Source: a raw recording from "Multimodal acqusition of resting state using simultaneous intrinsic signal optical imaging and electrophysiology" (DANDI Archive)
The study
The sensorimotor cortex of two anaesthetised squirrel monkeys was recorded at rest over 35 sessions, with intrinsic signal optical imaging and a 32-channel linear electrode array at the same time. The collection allows spontaneous blood-related fluctuations to be compared with local neural activity.

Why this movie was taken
It is one session of that collection, not chosen for what it shows: adult male monkey CS (15 years), array in somatosensory cortex, no stimulus. Left panel: still reference photo of the surface vessels, repeated in every frame. Right panel: change in reflected 630 nm light, without dye. Mid-gray is no change; darker usually means more deoxygenated haemoglobin, brighter less, a slow and indirect sign of neural activity. Single cells are not resolved. Harsh black-and-white speckle is likely glare, the electrode or noise. The 160 frames run from 0 to 159 s, 1 s apart, each averaging two raw frames (688-1007 of 1800, so an excerpt). The authors' processed signal, apparently filtered to slow fluctuations, is lightly smoothed and shown at fixed contrast, -0.023% to +0.023%. No motion correction was added. Scale not recorded; the view may be rotated or mirrored. The electrode recording is not shown.

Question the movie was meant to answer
Does reflectance of the resting cortical surface change over time without a stimulus, and if so, where and how?

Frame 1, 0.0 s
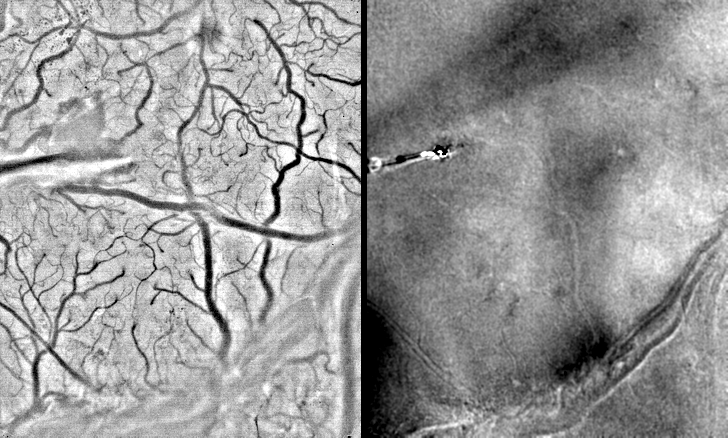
The sensorimotor cortex of this anaesthetised monkey is a sheet of neurons and glia fed by pial arteries, which send arterioles down into a dense capillary bed and drain through surface veins. The reference photo shows this branching network, with a pale membrane, probably dura or scar, along the lower margin. When neurons fire, they and their astrocytes use oxygen and signal to arteriolar smooth muscle and pericytes. Oxygen extraction raises deoxyhaemoglobin, while the following rise in flow washes it out. At 630 nm deoxyhaemoglobin absorbs strongly, so reflectance follows this balance. With no stimulus, the recording asks whether the balance drifts by itself, and whether it does so region by region.

The resting cortex is already uneven. Its deepest darkening, at the display limit, is in the lower-left corner, with a compact dark focus where a large vessel, probably a vein, reaches the membrane. A broad central patch of parenchyma is more mildly dark, consistent with more deoxyhaemoglobin, while tissue beside it, toward the membrane, is brighter and probably better oxygenated. A dark band crosses the cortex beyond the electrode. The central patch spreads beyond individual vessels, suggesting a capillary-bed contribution, though blood volume could also darken it. Sharp paired lines along the membrane probably reflect movement. One frame cannot show whether these domains fluctuate, nor link them to neuronal firing.

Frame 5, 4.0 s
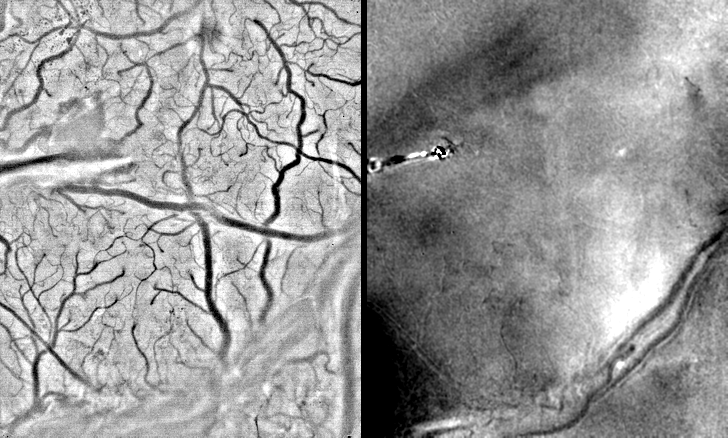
The resting cortex is changing its blood oxygen balance within seconds and without a stimulus, in different directions in different regions. The dark focus where the large vessel meets the membrane fades by 2 s and is gone by 4 s, while the central patch dissolves into its surroundings. Over the same seconds, parenchyma beside the membrane brightens steadily, as expected if inflow of oxygenated blood is washing out deoxyhaemoglobin, or if local blood volume is falling. The far end of the band beyond the electrode lightens too, while the lower-left corner stays at the dark limit and its darkness spreads inward. The timing is therefore regional. The opposite signs alone cannot exclude a shared change in pressure or lamp, because the processed signal holds the average of the whole field almost constant, so brightening in one place must be matched by darkening elsewhere; in fMRI, removing a global mean can create such negative correlations (PMC4923135).

Slow arteriolar vasomotion, near 0.1 Hz in anaesthetised rat cortex (PMC12715225), could contribute, as could spontaneous neuronal activity; four seconds cannot separate them. The strongest brightening hugs the membrane, so slight tissue displacement probably contributes there.

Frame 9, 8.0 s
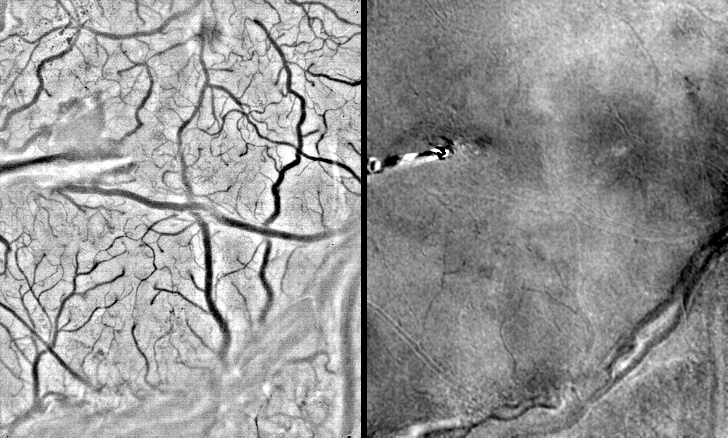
The cortex reverses much of its earlier imbalance while a new region loses brightness. Beside the membrane, the bright parenchyma fades steadily to near baseline by 8 s, as the dark lower-left corner and the band beyond the electrode also recover. Deoxyhaemoglobin is probably reaccumulating in the first region and being washed out of the other two, although changing blood volume could contribute.

Meanwhile, parenchyma around the winding vessel and its side branch falls from above baseline at 6 s, crosses it at about 7 s and forms a distinct dark patch by 8 s. Its spread beyond the vessel walls suggests the capillary bed is involved: oxygen extraction may be outpacing supply as inflow falls or local neurons use more oxygen. Rise and fall within several seconds fits vasomotion near 0.1 Hz, though the filtering also favours slow rhythms and one swing proves no cycle.

Fine paired edges sharpen along vessels, probably from slight movement or diameter change, but these narrow lines cannot explain the broad patch.

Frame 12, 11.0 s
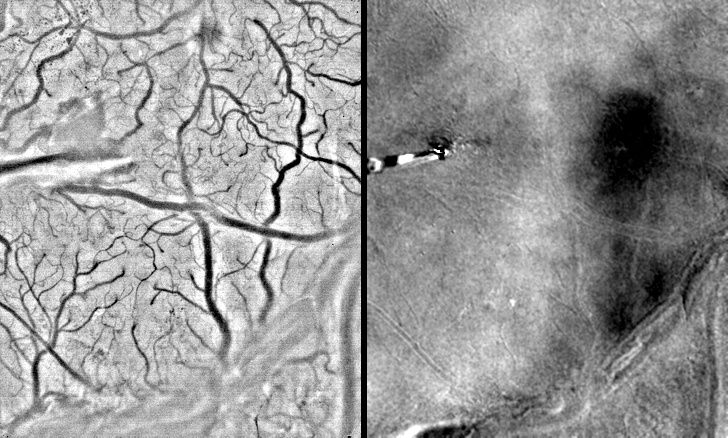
A focal part of the cortex is losing oxygenation, or filling with blood, much faster than its surroundings. The patch beside the winding vessel deepens steadily in place from 8 to 11 s, until its core reaches the display limit and its true depth is hidden. Its centre lies in the parenchyma among fine side branches rather than on the trunk, which fits a change in the capillary bed and small vessels more than in a draining vein.

From 9 s a second domain darkens near the membrane, around the lower stretch of the same vessel, with paler cortex between the two, and it too nears the limit by 11 s. Meanwhile parenchyma toward the lower left brightens. Some of that brightening may be arithmetic, since the field's average is held constant, but the dark domains are sharply confined, so a uniform pressure or lamp change could not draw them. Two separate territories falling almost together could share an arteriolar rhythm or be functionally coupled somatosensory patches whose neurons raise oxygen use. The reflectance alone cannot decide, and membrane movement may add to the second domain.

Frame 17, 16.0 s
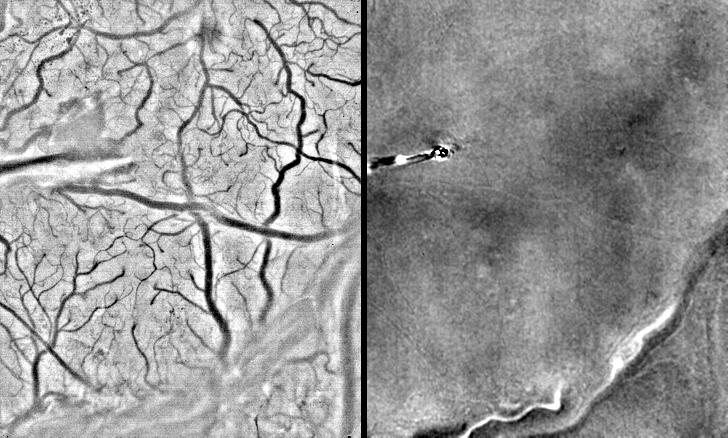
The two oxygen-poor or blood-filled domains recover one just after the other, so their imbalance was transient. The domain near the membrane is deepest at 11 to 12 s and has half cleared by about 14 s. The patch beside the winding vessel stays at the display limit from 11 to 14 s, its dark area largest at 12 s, then clears quickly, first on its membrane side and about a second later at its core, leaving a faint remnant at 16 s. Each domain fades largely in place, but this order runs away from the membrane, which could mean a travelling change or neighbouring beds on slightly different timing. Arterioles probably dilated again and washed deoxyhaemoglobin from the local capillary bed, or neuronal oxygen use fell; shrinking blood volume would look similar.

As these territories recover, the brighter cortex toward the lower left dims, and from about 14 s a weaker dark area gathers below the electrode, beside the long crossing vessel.

The patch took about 10 s to form and clear. If that is half a cycle, the rhythm is nearer 0.05 Hz, slower than the 0.1 Hz I suggested earlier. The sharpening edges along the membrane probably reflect tissue displacement, not oxygenation.

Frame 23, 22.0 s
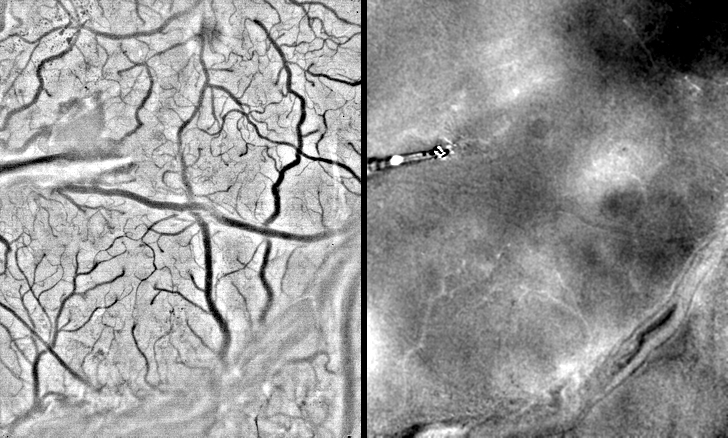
The patch beside the winding vessel has swung past baseline: from 17 s its membrane-side part brightens outward from a small focus, reaching its strongest around 20 to 22 s, while the former dark core rises only modestly. Inflow of oxygenated blood has probably overshot local oxygen use, washing out deoxyhaemoglobin, though falling blood volume or a filter rebound could contribute. Dark to bright takes about 9 s, which supports the slower rhythm near 0.05 Hz.

Neighbouring territories are out of step. A small domain immediately toward the membrane stays dark against the bright patch, and the area below the electrode deepens until about 18 to 19 s, then fades. From 17 s the far upper corner darkens, and the darkness spreads to the winding vessel's upper end, reaching the display limit; the lower-left corner meanwhile turns bright. This looks like separately timed local flow control or neuronal demand. A systemic pulse could still be hidden beneath it, because any change shared by the whole field is removed by the processing.

From 19 s thin bright lines also trace pial branches. Oxygenated blood reaching veins could cause this, but the membrane's edges reverse contrast simultaneously, so displacement is a strong alternative.

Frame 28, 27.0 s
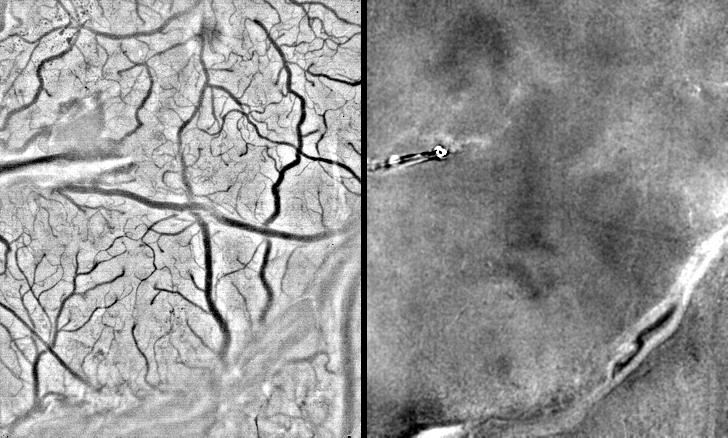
The cortex's strongest imbalances relax towards baseline together, while weaker new ones appear elsewhere. Beside the winding vessel, the bright parenchyma fades from about 23 s and is only a trace by 27 s; the dark territory at that vessel's upper end clears mostly between 23 and 26 s. Deoxyhaemoglobin is probably reaccumulating in the first as inflow subsides and being washed out of the second, although changing blood volume would look similar. The domain towards the membrane fades more slowly and blurs into its surroundings.

From 24 to 25 s, a narrow dark band emerges alongside the vessel running down to the long crossing vessel, and a patch beyond the electrode darkens from 25 s. The band's vessel-like course suggests deoxygenated blood draining there, or a change in vessel diameter, more than a broad capillary-bed change.

The fine bright pial lines fade while the membrane edges strengthen, so one rigid shift of the surface is a weaker explanation for both, though uneven movement remains possible.

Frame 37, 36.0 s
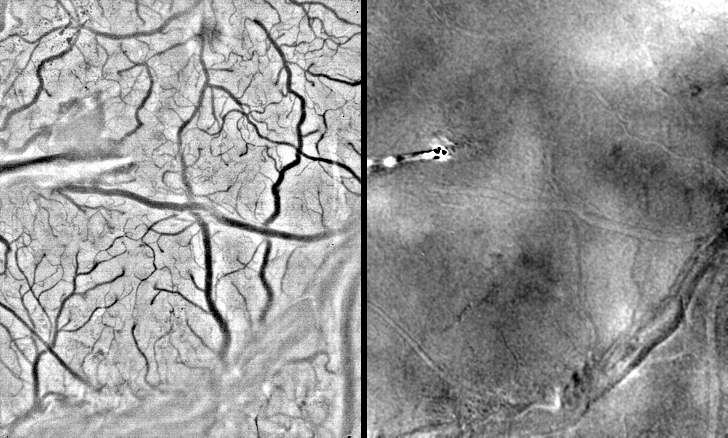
The cortex swings again, with neighbouring territories in opposite phases. Around the winding vessel's upper end, dark near 22 s, parenchyma brightens from 30 s and reaches the display limit around 33 to 34 s before easing. Oxygenated inflow is probably washing out deoxyhaemoglobin there, though falling blood volume would look similar. The patch beyond the electrode does the reverse, deepening until about 30 to 32 s and mostly clearing by 36 s.

By 30 s the band I linked to a draining vessel has broken into separate parenchymal foci, which weakens that reading and favours local capillary-bed changes. One focus near the crossing vessel fades as tissue beside the winding vessel darkens from 33 s. This could be spread or two domains in sequence. That tissue overlaps the membrane side of the patch that was dark at 12 s, but the core of that patch now sits at baseline. The pattern is therefore not a repeat, and the 24 s between them says little about a vasomotor or neuronal period.

Paired vessel outlines sharpen as the membrane edge reverses, probably displacement.

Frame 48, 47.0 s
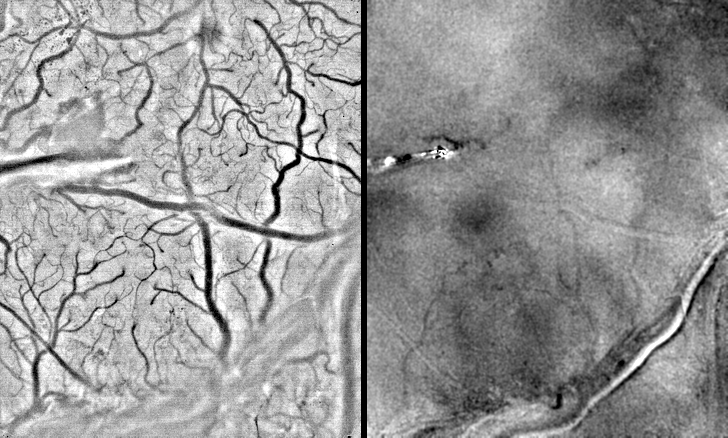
The cortex completes another swing, and the two territories along the winding vessel again exchange phase. The bright parenchyma at its upper end is lost by 38 to 40 s. A dark band gathers nearby from 42 s, deepens to 45 s, and its core then shifts toward the upper end by 47 s, so this domain is not fixed in place. Meanwhile the dark tissue lower along the vessel clears by about 40 s, and a bright patch grows beside it from 42 s. Deoxyhaemoglobin is probably accumulating in one and washing out of the other, or blood volume is changing oppositely.

With roughly similar phases returning after 22 to 25 s in both, the rhythm is nearer 0.04 Hz, though two swings through a slow filter are weak proof of an oscillator.

Below the electrode, a compact dark focus emerges by 43 to 45 s beside the crossing vessel and persists, suggesting local oxygen demand or reduced inflow. The pial vessel outlines sharpen to 43 s and then fade, probably from movement or calibre change.

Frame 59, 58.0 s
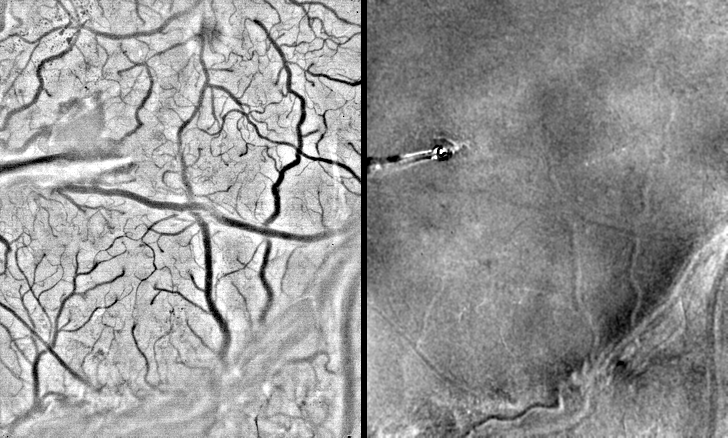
The cortex reaches another opposed extreme, then relaxes across several territories. The patch beside the winding vessel brightens to about 51 s, as if oxygenated inflow exceeds demand, and fades by 58 s. Beyond its upper end, the dark core moves farther from the membrane by 49 to 51 s, then clears by 56 s; this could be a travelling change or neighbouring domains in sequence.

The compact focus below the electrode joins a broader dark area that deepens to 51 to 52 s and dissolves by 56 s. Between 49 and 53 s the branching pial vessel within it also darkens along its course as a thin unpaired line. That fits deoxygenated blood, or a wider vessel, better than movement, whereas the larger lower vessels show paired edges that movement explains. The dark area's edge against the bright cortex runs close to the central vessel, perhaps marking separately supplied or functionally distinct tissue.

Bright peaks near 21 and 51 s, and upper-end dark peaks near 22 and 50 s, are 28 to 31 s apart, so my 22 to 25 s estimate was too short or the rhythm is irregular.

From 54 s, parenchyma beside the membrane darkens around the lower vessels, probably from accumulating deoxyhaemoglobin, though the membrane's changing edges suggest displacement contributes.

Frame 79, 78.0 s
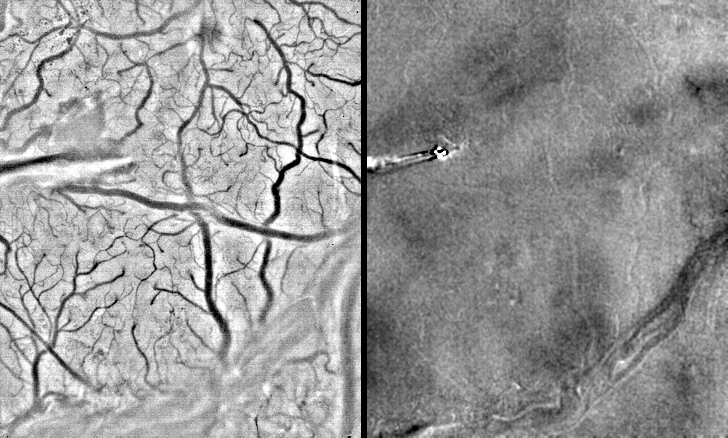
The cortex passes its imbalance between territories on different timescales, which weakens my case for one rhythm near 0.04 Hz. Parenchyma beside the membrane is darkest around 59 to 61 s and clear by about 65 s. A focus where the central vessel meets the membrane then darkens from 71 s, reaches the display limit by 73 to 74 s and is much weaker at 78 s. These overlapping events, about 13 s apart, could be deoxygenated blood reaching a vein or local volume change, though the membrane's edges reverse too, so displacement may contribute.

In open cortex the change is slower. A dark band along the central vessel at 61 s gives way to a core beside the winding vessel by 65 to 68 s, lasting to 75 s. This is either spread or neighbouring capillary beds in sequence. Another area beyond the electrode darkens from about 66 to 75 s.

Opposite these, cortex on the winding vessel's far side brightens to 74 s, probably as oxygenated inflow exceeds demand. It then dims to near baseline within 4 s, and dark foci appear beside and beyond the vessel. This is no faster than the clearing beside the same vessel at 14 to 18 s, so a vascular or neuronal change can account for it without movement.

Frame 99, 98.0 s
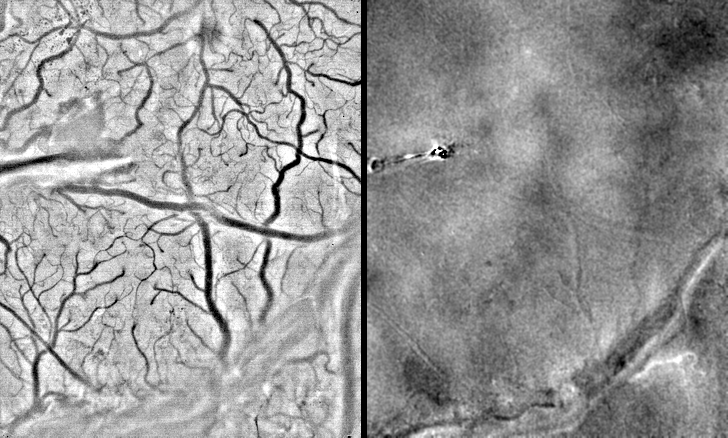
The cortex moves through several opposed oxygenation or blood-volume states, with dark domains arising in sequence. The foci beside the winding vessel at 78 s deepen into a broad territory by 81 to 82 s. By 85 s its core lies nearer the membrane, and it weakens by 88 s. Another patch, straddling the lower central vessel at 85 s, is replaced by a darker one between the two lower vessels, deepest at 89 s, which clears by 94 s. A weaker patch just beyond the electrode tip darkens and clears over the same seconds.

Opposite these, parenchyma toward the lower left brightens to 88 s, then darkens broadly by 95 s. Oxygenated inflow there probably falls below demand after exceeding it, although volume changes could look similar. The reversal takes about 7 s, much like the fastest swings beside the winding vessel, but it comes at its own time, which argues for locally timed control.

The outlines of the lower vessels vanish at 85 s and return by 88 to 90 s with their light and dark edges exchanged, while broad patches persist. Movement or calibre change probably accounts for the outlines alone.

By 95 to 98 s the far upper corner is darkening.

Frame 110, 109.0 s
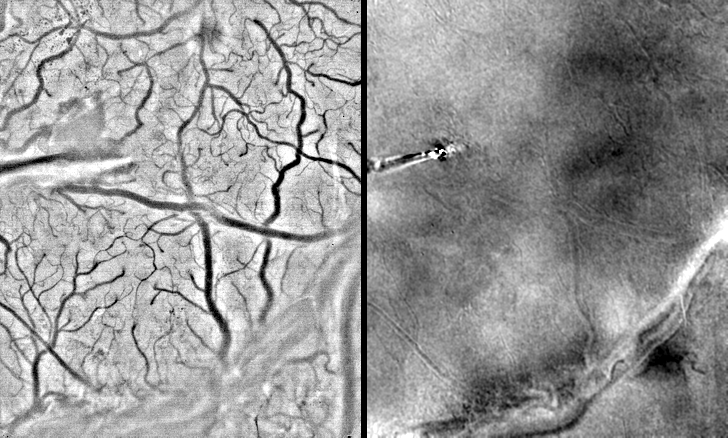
The cortex again hands its imbalance from territory to territory. The dark domain in the far upper corner is deepest around 99 to 101 s without reaching the display limit; by 102 to 103 s its centre lies over the winding vessel's upper end, and it then narrows to 109 s. New dark tissue strengthens lower down, between the winding and central vessels, from 104 s. As before, this could be spread or neighbouring capillary beds in sequence.

Below the electrode, tissue around the crossing vessel darkens from 102 s, peaks at 104 to 106 s and largely clears by 109 to 110 s, while cortex beyond the electrode brightens. Deoxyhaemoglobin probably builds up there before inflow washes it out, though volume changes would look similar. The dark area only partly overlaps those of 18 s and 51 s, so these may be neighbouring territories rather than one unit, and the unequal intervals suggest no fixed clock.

From 104 s vessel outlines sharpen, and by 109 s the membrane's edges and a spot beyond it have reversed contrast. Displacement probably explains these, and may add to the dark strip beside the membrane.

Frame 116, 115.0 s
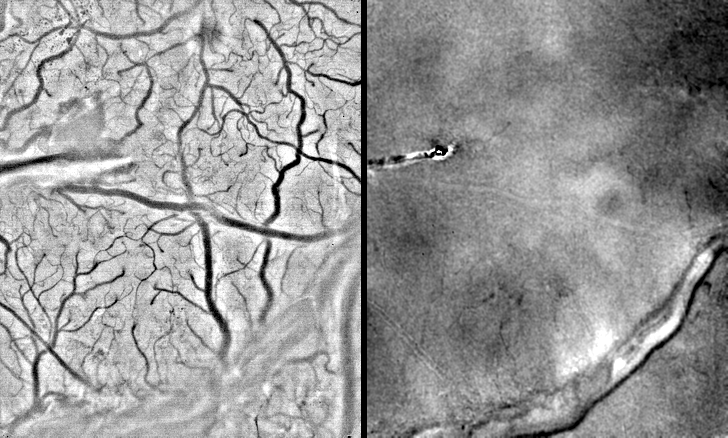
The cortex between the central and winding vessels regains oxygenation or loses excess blood, and it does so in spatial order rather than all at once. The dark territory holds until about 111 s, then clears from the central vessel outward: tissue beside the central vessel crosses baseline at about 110 to 112 s and tissue near the winding vessel at about 115 s. By then darkness remains mainly beyond the winding vessel, where the far upper corner has deepened. A small core just above the crossing vessel clears too, to about baseline by 115 s, and looks dark only because the parenchyma around it has already turned bright. Inflow has probably washed deoxyhaemoglobin from this spot as well, but with less overshoot; a local volume difference could look the same.

Between the two lower vessels, parenchyma brightens to about 112 s, then the bright area shrinks toward the membrane. Opposite it, across the central vessel, formerly bright cortex darkens by 114 to 115 s, so adjacent territories still swing separately.

The dark strip beside the membrane fades as vessel outlines weaken and the membrane's edges and the spot beyond change together, which supports a displacement contribution there.

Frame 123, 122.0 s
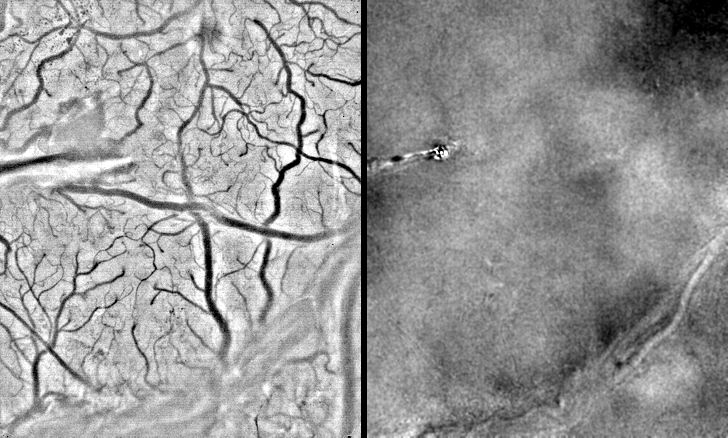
The cortex between the central and winding vessels overshoots baseline, then hands its bright state outward. Parenchyma just above the crossing vessel brightens to 118 s, close to the display limit at its centre, probably as inflow flushes deoxyhaemoglobin. The small core on its membrane side also rises slightly above baseline by 117 to 119 s, so it is a spot of weaker overshoot and not a lasting oxygen-poor pocket. By 122 s brightness lies mainly over and beyond the winding vessel, where dark tissue has cleared, extending the outward order of clearing. The ring and its core then dissolve, and a new faint dark area forms farther from the crossing vessel and nearer the central vessel, in tissue that was bright seconds before. Oxygen extraction is probably overtaking supply there, though blood volume could change similarly.

The far upper corner darkens to the display limit at 117 to 120 s, then its dark area shrinks, on its own timing.

Near the membrane, the bright tissue beside the central vessel disappears by about 121 s. A dark focus arises at the neighbouring lower vessel's end from 117 s, deepens by 120 s and spreads along the membrane. Deoxygenated blood may be collecting there, but the membrane's edges and the tissue beyond change together, so displacement probably contributes. The dark territory across the central vessel fades in place.

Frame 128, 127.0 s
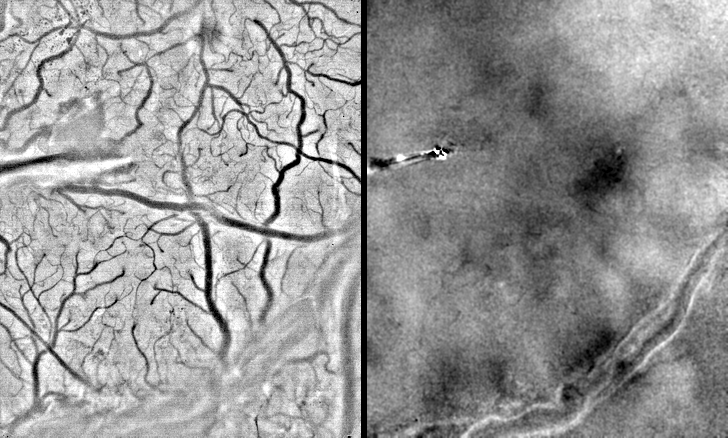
Tissue between the central and winding vessels reverses and becomes the cortex's strongest imbalance. The parenchyma that was brightest at 118 s crosses baseline by 122 s, deepens quickly from 123 s, touches the display limit at its centre by 125 to 126 s and is easing by 127 s. The dark core first appears on the side of the central vessel and extends toward the winding vessel, and it lies apart from the small ringed core seen earlier, which stays only weakly dark. A full swing within about 8 s fits inflow that overshoots and then falls behind oxygen extraction, although pooling blood or a filter rebound could look the same. Tissue just beyond the winding vessel stays bright, so the boundary probably separates differently supplied or differently active territories.

The far upper corner does the opposite, losing its darkness by 123 to 124 s and turning bright by 125 to 127 s, probably as oxygenated inflow overtakes extraction. Its separate timing suggests local control, although the processing removes any pulse shared by the whole field.

Beside the membrane, the dark focus at the lower winding vessel's end fades as another darkens at the central vessel's end, and separate patches darken farther toward the lower left. The membrane edges sharpen too, so displacement may contribute beside it, but it explains the broader patches poorly.

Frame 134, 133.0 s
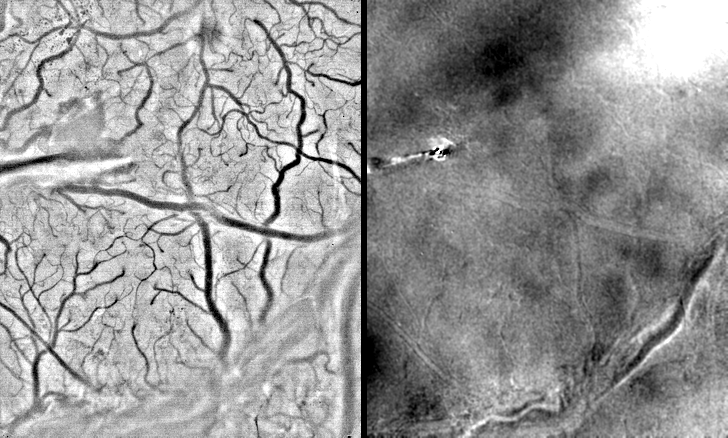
The dark core between the central and winding vessels recovers quickly, fading from 128 s to a faint remnant on its central-vessel side by 131 to 133 s. Inflow has probably caught up with oxygen extraction, or pooled blood has drained. The same tissue has gone from bright to dark and back to near baseline in about 13 s, which favours a transient swing of supply against demand over a permanently poorly supplied spot.

The strongest change moves to two distant territories that swing oppositely and almost together. Cortex beyond the electrode, beside the upper central vessel, darkens from 128 s, its centre touching the display limit by about 131 to 132 s, while the far upper corner brightens to its limit and keeps expanding. Deoxyhaemoglobin probably accumulates in one and washes out of the other. Blood shifting between them is possible, but no moving front is visible, and because the field's average is held constant, so large a bright area must push other tissue darker in this signal.

Beside the membrane, the dark focus fades while parenchyma at the lower-left edge darkens. Vessel outlines emerge at 132 to 133 s as the membrane edges change, suggesting displacement, which may contribute to new dark patches near the lower winding vessel.

